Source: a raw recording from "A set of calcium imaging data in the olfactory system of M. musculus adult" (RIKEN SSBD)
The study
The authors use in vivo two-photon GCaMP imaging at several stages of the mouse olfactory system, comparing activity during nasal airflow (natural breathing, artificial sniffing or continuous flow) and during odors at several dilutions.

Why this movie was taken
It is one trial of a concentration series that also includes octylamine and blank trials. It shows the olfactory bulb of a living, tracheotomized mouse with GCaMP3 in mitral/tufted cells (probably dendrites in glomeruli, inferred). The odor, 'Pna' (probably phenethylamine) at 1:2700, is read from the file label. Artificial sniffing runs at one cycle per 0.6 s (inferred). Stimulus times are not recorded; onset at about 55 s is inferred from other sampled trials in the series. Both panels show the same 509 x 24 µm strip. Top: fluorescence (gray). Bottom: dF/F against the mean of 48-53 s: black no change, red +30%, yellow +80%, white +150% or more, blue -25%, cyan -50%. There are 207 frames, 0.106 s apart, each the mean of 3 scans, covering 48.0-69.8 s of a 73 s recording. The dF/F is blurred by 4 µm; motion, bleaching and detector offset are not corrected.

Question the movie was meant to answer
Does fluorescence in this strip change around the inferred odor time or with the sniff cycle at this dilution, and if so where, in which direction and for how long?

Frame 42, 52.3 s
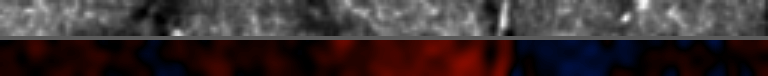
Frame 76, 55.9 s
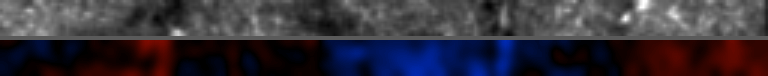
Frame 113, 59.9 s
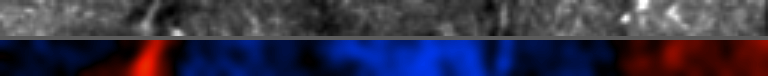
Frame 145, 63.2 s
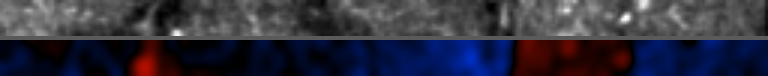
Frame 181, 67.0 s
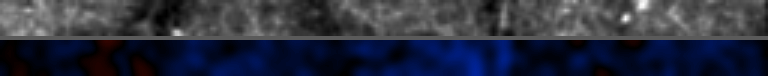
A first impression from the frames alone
Lower mean calcium comes with loss of sniff modulation, graded with dilution. The kymograph changes from alternating above and below rest to an almost continuous deficit from about 55 to 61.7 s, and the swing then returns. The notes measured a swing of about 67% of resting size in the blank, 37% here and 10% at 1:300. Losing rhythm as well as level is expected if airflow-driven glutamate input falls, for instance because the amine suppresses sensory neurons responding to airflow. Strong postsynaptic inhibition or an indicator near its floor would look similar. A graded loss of mechanically driven rhythm would be an odor-airflow interaction at the first synapse, but that remains inference.

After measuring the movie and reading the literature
Amine odors flatten a glomerulus's sniff rhythm
In one mouse, all three amine-odor trials that could be compared with the original dimmed the same patch of olfactory-bulb dendrites and shrank its sniff-by-sniff calcium rhythm in proportion, almost to nothing at the stronger doses, while a nominally odor-free trial produced a weaker version of the same change.

What cannot be tested comes first. The proposed cause, less airflow-driven input from sensory neurons, needs sensory-axon or glutamate imaging of this glomerulus and flow-matched blanks. Neither is in these files. The one blank opened came out partly against an odor-only reading.

What is seen is solid. Between odor puffs, artificial sniffing makes the middle tuft of mitral/tufted dendrites brighten and dim every 0.6 s. In 4 of 4 odor trials it darkens and its swing shrinks. For 'Pna' the mean falls 28% and swing is 0.35 of baseline at 1:2700, 37% and 0.09 at 1:300; for octylamine, 34% and 0.30 at 1:2700, 39% and 0.02 at 1:900. That is grading in 2 of 2 odors, with two dilutions and single trials in one mouse. Raw swing ratios are free of additive offset. Motion, saturation and repeated frames do not explain it, nor does three-scan averaging, which is the same before and during odor.

In the blank, the same tuft steps down 12% and up 14% at the same times, against a largest baseline step of 5%, while a neighbor steps up 27%. Its swing falls to 0.67. Residual odor, solvent or a valve-linked flow change may therefore contribute to the 1:2700 effect.

Level and rhythm are nearly one change in this tuft. Amplitude follows mean level within 5 of 5 trials (r 0.94-0.98), with no odor-period effect at matched level. So losing rhythm as well as level is not separate evidence for reduced input. The line suits one sniff-locked drive being scaled down. A simulated subtractive threshold would have bent it detectably in 94-100% of runs, though a supralinear indicator could hide that. The rule is not general: the left and mid-left tufts lose extra amplitude during odor at matched level.

Inhibition from neighbors stays open. In Pna 1:300 the middle tuft is silenced before neighbor R1 is excited and recovers while R1 is at +99%; but in octylamine 1:900 it stays low while R1 is excited, and in the blank R1 rises as it falls. R1 alone does not set it; unseen glomeruli could.

The nearest paper opened, PMC8059884, pairs suppressed mitral/tufted calcium with suppressed glutamate and reports inhalation coherence falling with concentration. What may be new is only the shared, dilution-graded line of level and swing in a suppressed tuft. The probable source paper could not be opened; the 'Fig6-S6' file name suggests these trials are plotted there.

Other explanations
1. Lateral/postsynaptic inhibition (~0.35). For: neighbors are excited in every trial, including R1 at +27% in the blank's first 3 s, when the middle falls 19%; octylamine drives R1/R2 to +95 to +177%; in octylamine 1:900 the middle stays low (-35%) while R1 is still +112%. Against: in Pna 1:300 the middle is at -36% when R1 is -12% and R2 +7%, and recovers to -13% while R1 is +99% and the process at x 135-155 is +169%. So R1 alone does not set it; unseen glomeruli could.
2. Indicator floor (~0.9 that it limits the two strong trials; ~0.1 that it explains the whole). For: a shared floor near -38%. Against: among odor windows above -34% (14 of 25), amplitude still tracks mean, r = 0.79.
3. Valve/flow change or residual odor (~0.9 that it explains the blank; ~0.1 that it explains the odor trials alone). For: blank steps at the same times. Against: the blank's other tufts keep or raise their swing (1.07-1.37) and the odor trials lose far more.
4. General fall in nasal airflow (~0.1). For: left tuft swing falls to 0.53-0.69 at nearly unchanged mean in 3 of 4 odor trials. Against: octylamine 1:2700 leaves left at 1.21 and mid-left at 0.99 while the middle falls to 0.30.
5. Focus, motion, bleaching (<0.03): lateral shift at or below 0.05 px; opposite changes in neighbors; recovery.

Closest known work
Nearest: PMC8059884 (opened, passages read), glutamate and M/T calcium imaging, including a 2 Hz inhalation analysis. Same: suppressive M/T responses go with reduced glutamate, attributed possibly to receptor-level inhibition, adaptation or external tufted cells; inhalation coherence of glutamate falls with concentration (0.86, 0.75, 0.56). Left as new: in a suppressed tuft, level and clean-air sniff swing fall together along one line, graded with dilution; not seen in the passages read.
PMC6597857 (opened, passages): cites odorant suppression in about a third of M/T cells and more at 2 Hz inhalation; detection depends on baseline activity. Differs: no graded loss of a clean-air rhythm in what was read.
PMC11908152 (opened, passages): M/T glomerular responses that decrease with concentration, explained by inter- and intraglomerular inhibition. Differs: sniff rhythm not treated in what was read.
PMC7335155 (opened, passages): antagonism in sensory neurons; cites Inagaki et al. on inhibition in vivo. Differs: mixtures, not airflow rhythm.
PMC7378796 (opened, passages): baseline sniff-locking and odor inhibition. Differs: no dilution-graded loss in what was read.
PMC13116878 (opened, passages; abstract): airflow contributes to basal glomerular activity. Differs: no odor-graded loss in what was read.

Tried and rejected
- Offset as cause of the graded ratios: rejected; raw ratios are offset-independent.
- Motion, repeated frames, saturation: rejected.
- Projection, averaging, excerpting: each frame averages 3 scans (0.106 s) in a 0.6 s cycle, equally in baseline and odor, so it cannot selectively flatten one period. Display blur does not mix the tuft thirds into the result. The 48-69.8 s excerpt includes baseline and recovery; octylamine 1:900 had not fully recovered by its end.
- A flat blank: rejected.
- Rhythm loss as a second, independent effect: not supported at matched mean in the middle tuft. Against one simple rule for all tufts: the left tuft (-0.97 +/- 0.34) and mid-left tuft (-0.63 +/- 0.27) do lose extra amplitude during odor at matched mean; mid-left swing is 0.42 and 0.55 in the Pna trials with only -12 and -5% mean.
- R1 excitation as sole inhibitor: disfavored by Pna 1:300, though octylamine 1:900 and the blank fit it.
- Baseline-only windows give a weaker mean-amplitude correlation, r = 0.63, 25 windows.
- Phase shift: +27 degrees relative to the left tuft in Pna 1:2700, not repeated.

